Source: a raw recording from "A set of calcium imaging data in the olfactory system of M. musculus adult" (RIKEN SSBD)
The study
In vivo two-photon GCaMP imaging of sensory neurons, their axon terminals in olfactory bulb glomeruli, and mitral/tufted cells, comparing activity during nasal airflow (natural, artificial sniffing or continuous) and during odors at several dilutions.

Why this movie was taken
It is one trial of a series pairing benzaldehyde or valeraldehyde with periodic or continuous airflow; it was not selected for what it shows. Here: valeraldehyde 1:100, continuous airflow (both inferred from file labels; the odor may still be pulsed). Target: mitral/tufted cells, probably dendrites in glomeruli (inferred). GCaMP variant not recorded. Both panels show the same 509 x 24 µm strip, 0.66 µm per pixel, enlarged 3x. Top, gray: fluorescence, fixed contrast, lightly smoothed. Bottom: dF/F against the mean of 47-52 s, 4 µm blur: black no change, red +30%, yellow +80%, white +150% or more, blue -25%, cyan -50%. 207 frames, 0.106 s apart, each the mean of 3 scans, covering 47.0-68.8 s of a 76 s recording. Stimulus times are not recorded; odor onset near 54 s is only inferred from sampled trials of the series. There is no breathing trace and no motion or bleaching correction; detector offset was not subtracted.

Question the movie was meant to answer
Does fluorescence along the strip change during the odor period under continuous airflow, and if so where, when and in which direction?

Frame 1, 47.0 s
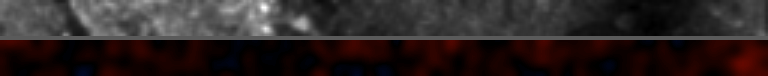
Mitral and tufted cells are the olfactory bulb's output neurons, and this strip probably crosses their dendritic tufts in several glomeruli. Each glomerulus collects axons from sensory neurons expressing one odorant receptor. Those axons release glutamate onto the tufts, while periglomerular and short-axon cells provide inhibition within and between glomeruli, so an odor can excite some outputs and suppress others. GCaMP reports the resulting calcium, a slow and indirect readout of spiking and synaptic input. In other work, airflow alone can drive sensory neurons mechanically, and sniffing gives mitral/tufted activity a rhythm. Continuous flow removes the imposed airflow rhythm, so this trial asks what valeraldehyde adds to a steady background.

For now the tissue appears to be at rest, before the inferred odor onset. One stretch of neuropil has bright, fine-grained resting fluorescence, cut by a narrow oblique gap that is probably a vessel or a glomerular border; compact bright spots at its edge could be thick dendrites or a small soma. The adjoining neuropil is dimmer, reflecting less indicator, lower resting calcium or a different depth. Most of the strip sits near baseline, with a weak rise in a dim patch at the far end that could be spontaneous activity or noise.

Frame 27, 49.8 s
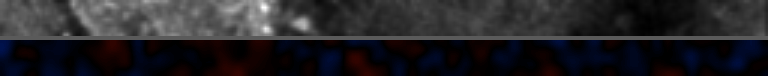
The mitral/tufted network stays at rest over these three seconds: no patch of neuropil gains or loses calcium in a lasting way. The weak rise at the dim far end, which I left open as possible spontaneous activity, turns into a dip within about half a second, reappears faintly and fades again, so it cannot be counted as a response.

The small neuropil stretch beyond the oblique gap also drifts slightly up and then down, partly out of step with the bright neuropil next to it. Tufts in one glomerulus share sensory input and are coupled, so separate glomeruli could fluctuate independently, but changes this small could equally be photon noise or slight tissue movement. If continuous airflow is already on, any mechanical drive is not producing a visible rhythm or build-up here. Resting near zero is partly built in, because these frames belong to the baseline average.

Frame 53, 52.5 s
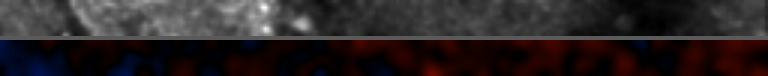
The mitral/tufted network still rests: the dim neuropil beyond the bright stretch flickers upward but has not clearly begun to gain calcium. A weak increase appears at its far end around 52.0 s and is gone by 52.2 s; a second, broader one covers about half of the dim region at 52.4-52.5 s, up to the compact bright spots. Averaged over the region it is only about 3%, and rises of similar size and extent came and went within a few tenths of a second near 47.9, 49.1 and 50.8 s. So it does not yet stand out from the resting fluctuation.

The bright neuropil stays near baseline and the small stretch beyond the oblique gap dips slightly, so the strip is not brightening in proportion everywhere. Separate tufts receiving their own spontaneous or airflow-driven input could do this, since each glomerulus has its own sensory axons. Photon noise, slight focus movement or a little added background light, all of which weigh most on dim tissue, are at least as likely. Only a rise that persists or grows would count as a response.

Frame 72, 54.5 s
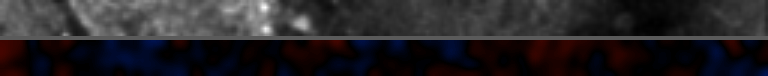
The mitral/tufted network still shows no sustained response. The weak rise in the dim neuropil lasts somewhat longer than earlier flickers, thinning out until about 53.1 s, but it gives way to a slight dip near 53.4 s, returns at 53.9 s and breaks up again by 54.2 s. The bright neuropil dips and recovers weakly, at slightly different moments and close to noise. Such rapid reversals of a few percent are hard to explain by calcium alone, because GCaMP signals usually take several hundred milliseconds to decay. Photon noise in dim tissue and small axial movements are likelier.

The small stretch beyond the oblique gap goes from a slight dip at 52.5 s to a coherent rise of about 10% at 54.0 s, which eases but partly survives until 54.4 s. Its timing fits the inferred odor onset, so tufts there could be starting to receive sensory input, but it is only a little larger than a similar swing at 49.1 s and needs to persist or grow.

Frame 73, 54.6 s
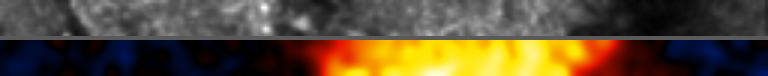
The mitral and tufted dendrites in the formerly dim neuropil have switched on together, the first clear response of the trial. Within one 0.1 s step, calcium signal there goes from baseline to roughly +80% or more, across nearly 200 µm. That is wide for one mouse glomerulus, so two neighbours may be involved. Fine-grained tuft texture emerges in the raw fluorescence, while the bright neuropil stays near baseline or slightly below, and the compact bright spots and oblique gap hold position. That regional selectivity argues against tissue movement as the main cause.

The timing suits valeraldehyde arriving: sensory axons carrying a matching receptor probably release glutamate synchronously, and external tufted cells and dendritic gap junctions could amplify and align the response. Calcium entry through NMDA receptors and voltage-gated channels would then light the tuft. No direction of spread is resolved.

The stretch beyond the oblique gap has lost its rise, so my suggestion of an early response there was probably wrong.

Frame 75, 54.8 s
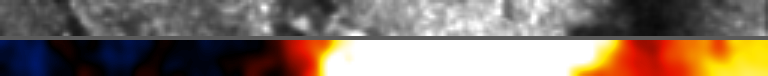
The odor is now recruiting a second group of mitral/tufted dendrites. The far-end neuropil, slightly below baseline at 54.6 s, reaches about +30% at 54.7 s and about +80% at 54.8 s, with faint texture emerging in its raw fluorescence. It therefore lags the first responders by about 0.1 s. Its sensory axons probably carry a receptor that valeraldehyde activates more weakly or slowly, though glomerular circuits could also set the delay.

The first region passes +150% by 54.7 s and its raw brightness then rises little, suggesting that its steepest calcium entry is over. Its borders barely move, as expected if excitation stays within glomeruli. The very dark tissue between the two regions gains less than the far end by 54.8 s, which argues against a wave crossing it; stray light from active tufts could explain much of that gain. The bright neuropil remains near baseline, so recruitment is still selective.

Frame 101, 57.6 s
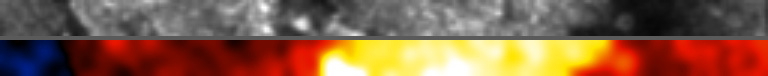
The mitral/tufted dendrites now follow a fast, regular drive: calcium rises and falls about every 0.6 s. In the first region new peaks come near 55.5, 56.1, 56.7 and 57.3 s, with troughs between them that deepen to about +115% by 57.6 s; raw fluorescence, which shows what the saturated dF/F hides, puts the peaks near +200%. The far end keeps the same beat about 0.06 s later, between roughly +20-50% and +70-95%. Each upstroke needs renewed calcium entry. The resting tissue showed no such rhythm, so pulsed valeraldehyde in a steady flow is the likeliest pacemaker, though residual breathing or recurrent circuits could contribute. In other work, mitral and tufted cells follow odor pulses well beyond this rate [PMC9145232].

The bright neuropil joins weakly, climbing from about 55.1 s to 10-15%. Its own swings of 2-3% run nearly opposite to its neighbour's, which argues against stray light and suggests slower input or inhibition timed by the active tufts. The stretch beyond the oblique gap lost its brief rise at onset and stays a few percent below baseline, consistent with weak lateral inhibition but close to its resting fluctuation.

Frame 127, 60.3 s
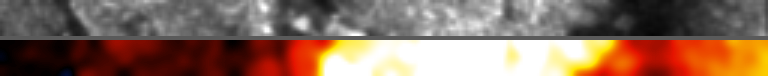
The mitral/tufted dendrites go through five more cycles of the 0.6 s drive, peaking near 57.9, 58.5, 59.1, 59.7 and 60.3 s, which makes ten since onset. The beat stays regular but the response has adapted: in raw fluorescence the first region's peaks are about a fifth smaller than at the start, with most of the loss in the early cycles, and its troughs now reach about +110%. The far end adapts more, its peaks falling from about +95% to +60% and its troughs to about +15%. Its proportionally deeper troughs fit weaker input that drops nearer threshold between pulses. Desensitising sensory neurons, reduced glutamate release or growing inhibition could each cause the decline. Shared pulsed input remains the simplest explanation for both regions.

The bright neuropil holds near +10-15% and still peaks when its neighbour troughs, as expected if its input is slower or is checked by inhibition on each pulse. The stretch beyond the oblique gap is lowest near 57.8 s, then returns almost to baseline by about 60 s while its neighbours are still strongly driven. If lateral inhibition acts there, it fades during the odor; slow drift would look similar.

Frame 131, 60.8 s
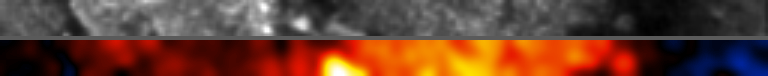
The mitral/tufted dendrites are losing their odor drive: after the tenth peak, calcium keeps falling past the point where every earlier trough turned upward. Within 0.5 s the first region drops from about +150% to about +50%, well below the +105-120% troughs of the preceding cycles. The fall is no steeper than between earlier pulses; what differs is that the next upstroke, due by about 60.7 s, does not come. Both responsive regions decline together, so shared sensory input has probably stopped, and ten pulses at 0.6 s would make a 6 s odor.

The far end falls steadily from about +60%, crosses baseline at about 60.7 s and keeps going, to roughly -5 to -10% at 60.8 s. Passive calcium clearance should slow near rest, so its tufts may be losing tonic activity, perhaps through periglomerular inhibition outlasting excitation; a focus shift in such dim tissue could add to the dip.

A small patch near the compact bright spots stays near or above +150%, suggesting a dendrite or cell with stronger or longer-lasting calcium. The bright neuropil keeps its weak rise, so the decline is not strip-wide.

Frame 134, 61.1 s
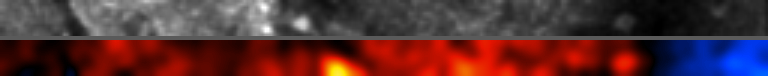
The far-end mitral/tufted dendrites are now clearly below rest, so they have lost more than the odor drive. The fall deepens in every frame, to about -20% on average and -25% in places, across the whole far end. Losing stray light from active neighbours could only return this tissue to baseline. Periglomerular inhibition of tonic activity is one plausible cause. Reduced tonic input is another: in other work, suppressed mitral/tufted calcium nearly always came with a matching drop in glutamate input, with little sign of lateral inhibition [PMC8059884]. A repeat of this stimulus shows the same fall, and benzaldehyde trials do not, so a chance focus shift is unlikely.

The first region keeps losing calcium, but more slowly, from about +50% to roughly +25%. This slowing fits clearance and GCaMP unbinding, with a time constant of about 0.3 s, after sensory drive has stopped. The beat expected near 60.9 s is missing, which supports odor offset.

The persistent bright patch coincides with an oblique process, probably a thick dendrite, which is also dimming and falls to about +100%. At the first region's far border, a round, soma-like body holds near +30%. The bright neuropil keeps its weak rise.

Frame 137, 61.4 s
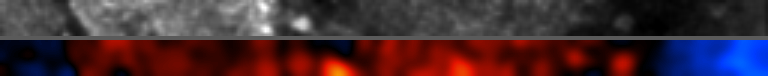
The first region's mitral/tufted dendrites are nearly back to resting calcium, with the fine tuft neuropil clearing ahead of thicker structures. Most of the tuft area slides from about +25% to +15%, while the oblique process falls from about +100% to roughly +60% and the soma-like body stays near +25-30%. Thick dendrites and somata have less membrane per volume, so pumps probably empty them more slowly, though stronger activity there would also leave a longer tail.

The far end stops falling and holds near -20 to -25%. A plateau would fit tonic firing already largely silenced, by inhibition or by loss of its input, but a steady focus offset would look the same.

The stretch beyond the oblique gap slips just below baseline again, within its earlier range, while the bright neuropil keeps its weak rise. Through the odor response no gap between upstrokes exceeded about 0.6 s; calcium has now fallen for about 1.1 s without one, so odor offset is well supported.

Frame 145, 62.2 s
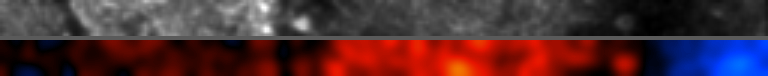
The first region's mitral/tufted dendrites are active again, though only weakly. Until 61.9 s they kept clearing calcium, to about +10%, and the oblique process fell from about +60% to +25%, as expected of a slower-emptying thick dendrite. From 62.0 s most of the region rises together, reaching about +25% by 62.2 s, with a mid-region spot near +55%. Such a step needs new calcium entry.

The rise comes after the 0.6 s beat has been silent for about a second and a half, and it is far smaller than any odor-driven upstroke, so it is unlikely to be another odor pulse of the same kind. Residual valeraldehyde, steady airflow acting on the sensory neurons, or rebound bursting of external tufted cells could each cause it. Odor offset remains likely.

The far end, which followed every earlier upstroke, stays near -25%. Its tufts are either still inhibited, short of tonic input or below threshold. The bright neuropil's weak rise is fading slightly.

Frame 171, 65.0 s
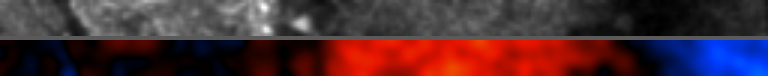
The first region's mitral/tufted dendrites settle into a weak, sustained activation instead of returning to rest. Calcium stays between about +23% and +35%, averaging near +28%, and the mid-region spot eases from about +55% to +40%. Since this tissue had already cleared to about +10% at 61.9 s, holding the higher level needs continued calcium entry, perhaps from residual valeraldehyde, airflow-driven sensory input or persistent external tufted cell firing. The 0.6 s beat seen during the odor is absent, so this drive is not visibly pulsed. A low near 63.4 s and a high near 64.2 s exceed frame noise but look like slow, irregular variation.

The soma-like body fades unevenly from about +25% to +10% while the tufts stay active, so it may belong to a cell that doesn't share this drive.

The far end remains near -20 to -25%, about 4 s after crossing baseline. Such long suppression could reflect prolonged inhibition or lost tonic input. The bright neuropil keeps its sharp texture, arguing against a large focus shift, and its weak rise is largely gone by 64.6 s.

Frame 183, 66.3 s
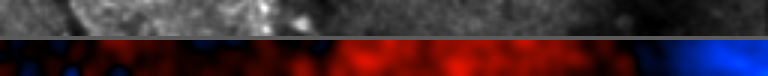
The first region's mitral/tufted dendrites stay weakly active, with a brief low at the end. Calcium holds near +25-30% until about 66.0 s and eases to about +23% by 66.2 s. It then dips to roughly +18% at 66.3 s, with the stretch just before the mid-region spot down to about +16% and the spot's brightest part near +30%. The whole region dims together, so the tufts' shared drive may have weakened for a moment, letting pumps clear calcium faster than it enters. One low frame, only slightly below earlier lows near +23%, cannot show that the activation is ending.

The soma-like body stays near +10% rather than continuing to fade, so my case for it lacking the tufts' drive was weak.

The far end stays near -20 to -25%, unaffected by its neighbour's dip. That independence fits separate circuits, with prolonged inhibition or lost tonic input, though slow drift or bleaching remains possible. The bright neuropil stays near baseline.

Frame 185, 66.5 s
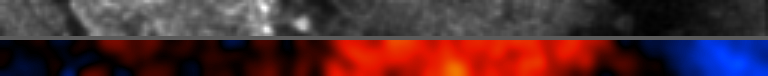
The first region's mitral/tufted dendrites are taking in calcium again, so their weak activation persists. Calcium rises modestly by 66.4 s and then more steeply, from roughly +18% to +31% by 66.5 s, with the brightest part of the mid-region spot reaching about +55%. The stretch before that spot, which had dipped furthest, refills too. Gain across the whole region within 0.2 s suggests a fresh bout of shared input, perhaps residual valeraldehyde or airflow acting on sensory neurons, synchronised by external tufted cells and dendritic coupling.

This upstroke only restores the earlier level and does not start from rest. It is a small fraction of an odor-driven upstroke, and nothing here ties it to the 0.6 s odor rhythm.

The far-end tufts stay near -20%, so the renewed drive still doesn't reach or overcome their suppression. The bright neuropil remains near baseline, which argues against a strip-wide artefact.

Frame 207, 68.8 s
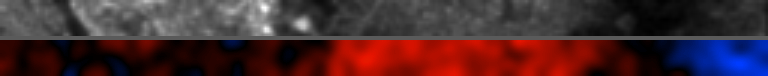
The first region's mitral/tufted dendrites remain weakly active and fluctuate slowly. Calcium eases from about +30% to +23% by 67.6-67.9 s, returns near its earlier level at 68.0-68.3 s, then falls to about +21% by 68.8 s. The mid-region spot varies alongside, from about +55% to +30% at the end. These slow, irregular swings lack the 0.6 s beat of the odor period, so whatever sustains this activity is not visibly pulsed.

The far end is still suppressed 8 s after crossing baseline but is recovering slowly. It rises from about -25% early in the suppression to about -18% now, with a brief lift to about -15% near 67.4-67.9 s that ends by 68.1 s as its neighbour brightens. A gradual return fits inhibition wearing off or tonic input coming back. The weak opposition between the two regions could reflect lateral inhibition driven by the active tufts, but opposite slow trends or slight axial motion could produce it too.

The bright neuropil stays near baseline. Overall, the trial shows a selective, 0.6 s-paced excitation for about 6 s, then weak persistent activity in one region and lasting, slowly relaxing suppression in another; without stimulus times, residual odor and airflow cannot be separated.

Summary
Mitral and tufted cells receive odor input from sensory axons in glomeruli, where local interneurons can also inhibit them. Their calcium stayed near baseline from 47.0 s, with small reversing fluctuations and no rhythm, until 54.5 s. At 54.6 s dendrites across nearly 200 µm, possibly two glomeruli, switched on together to about +80% or more, passing +150% by 54.7 s. The far-end neuropil followed about 0.1 s later and reached about +80-95%. Both regions then pulsed together through ten cycles about 0.6 s apart, the first region losing about a fifth of its peak height and the far end more than a third. The bright neuropil gained only 10-15%, swinging nearly opposite to its neighbour, and the stretch beyond the oblique gap sat a few percent low for most of the odor, within its resting range.

After the tenth peak, at 60.3 s, the next upstroke did not come, probably because valeraldehyde ended. The first region cleared to about +10% by 61.9 s, then reactivated weakly and wandered around +20-35% until 68.8 s without the beat. The far end crossed baseline at about 60.7 s, reached about -25% and recovered only to about -18%.

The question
The movie answers most of this. Fluorescence clearly changes, and differently along the strip. The first region jumps at 54.6 s, the far end by 54.8 s, and the bright neuropil rises weakly from about 55.1 s. Strong activation lasts about 6 s. Afterwards the far end lies below baseline while the first region stays weakly above it. Before and after the odor no 0.6 s rhythm is present, whereas trials of this series labelled periodic airflow carry it at rest, which supports the continuous-airflow label. Its appearance only during the response suggests that the odor itself was pulsed. Without stimulus times or an airflow-only trial, the movie cannot prove that, or separate residual odor from airflow in the late activity.

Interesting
1. The far-end tufts switch from excitation to lasting suppression. A second trial of the same stimulus shows the same fall and slow recovery, and benzaldehyde trials, which do not excite this region, lack it, so I am fairly confident it is neural. Lost tonic input or inhibition could cause it; in other work, suppressed mitral/tufted calcium usually accompanied reduced glutamate input [PMC8059884]. The exact depth is uncertain because detector offset was not subtracted. Imaging glutamate alongside calcium, with local GABA receptor block, would test it.

2. Responses beat every 0.6 s under nominally continuous airflow, in two regions together, while the bright neuropil peaks about 0.3 s later. I am confident of the beat and less sure of its source: pulsed odor fits best, and mitral/tufted cells can follow odor pulses [PMC9145232]. Recording odor concentration, airflow and respiration, alongside sensory terminal imaging, would settle this and show whether the bright neuropil's opposite phase is slow input or inhibition.

3. The first region reactivates weakly near 62.1 s after nearly clearing, and the repeat trial does so more gradually. Residual odor, airflow-driven input or external tufted cell firing could sustain it. I am confident of the reactivation, not its source. Measuring odor washout, stopping airflow after the odor, and blocking glutamate receptors would distinguish these.

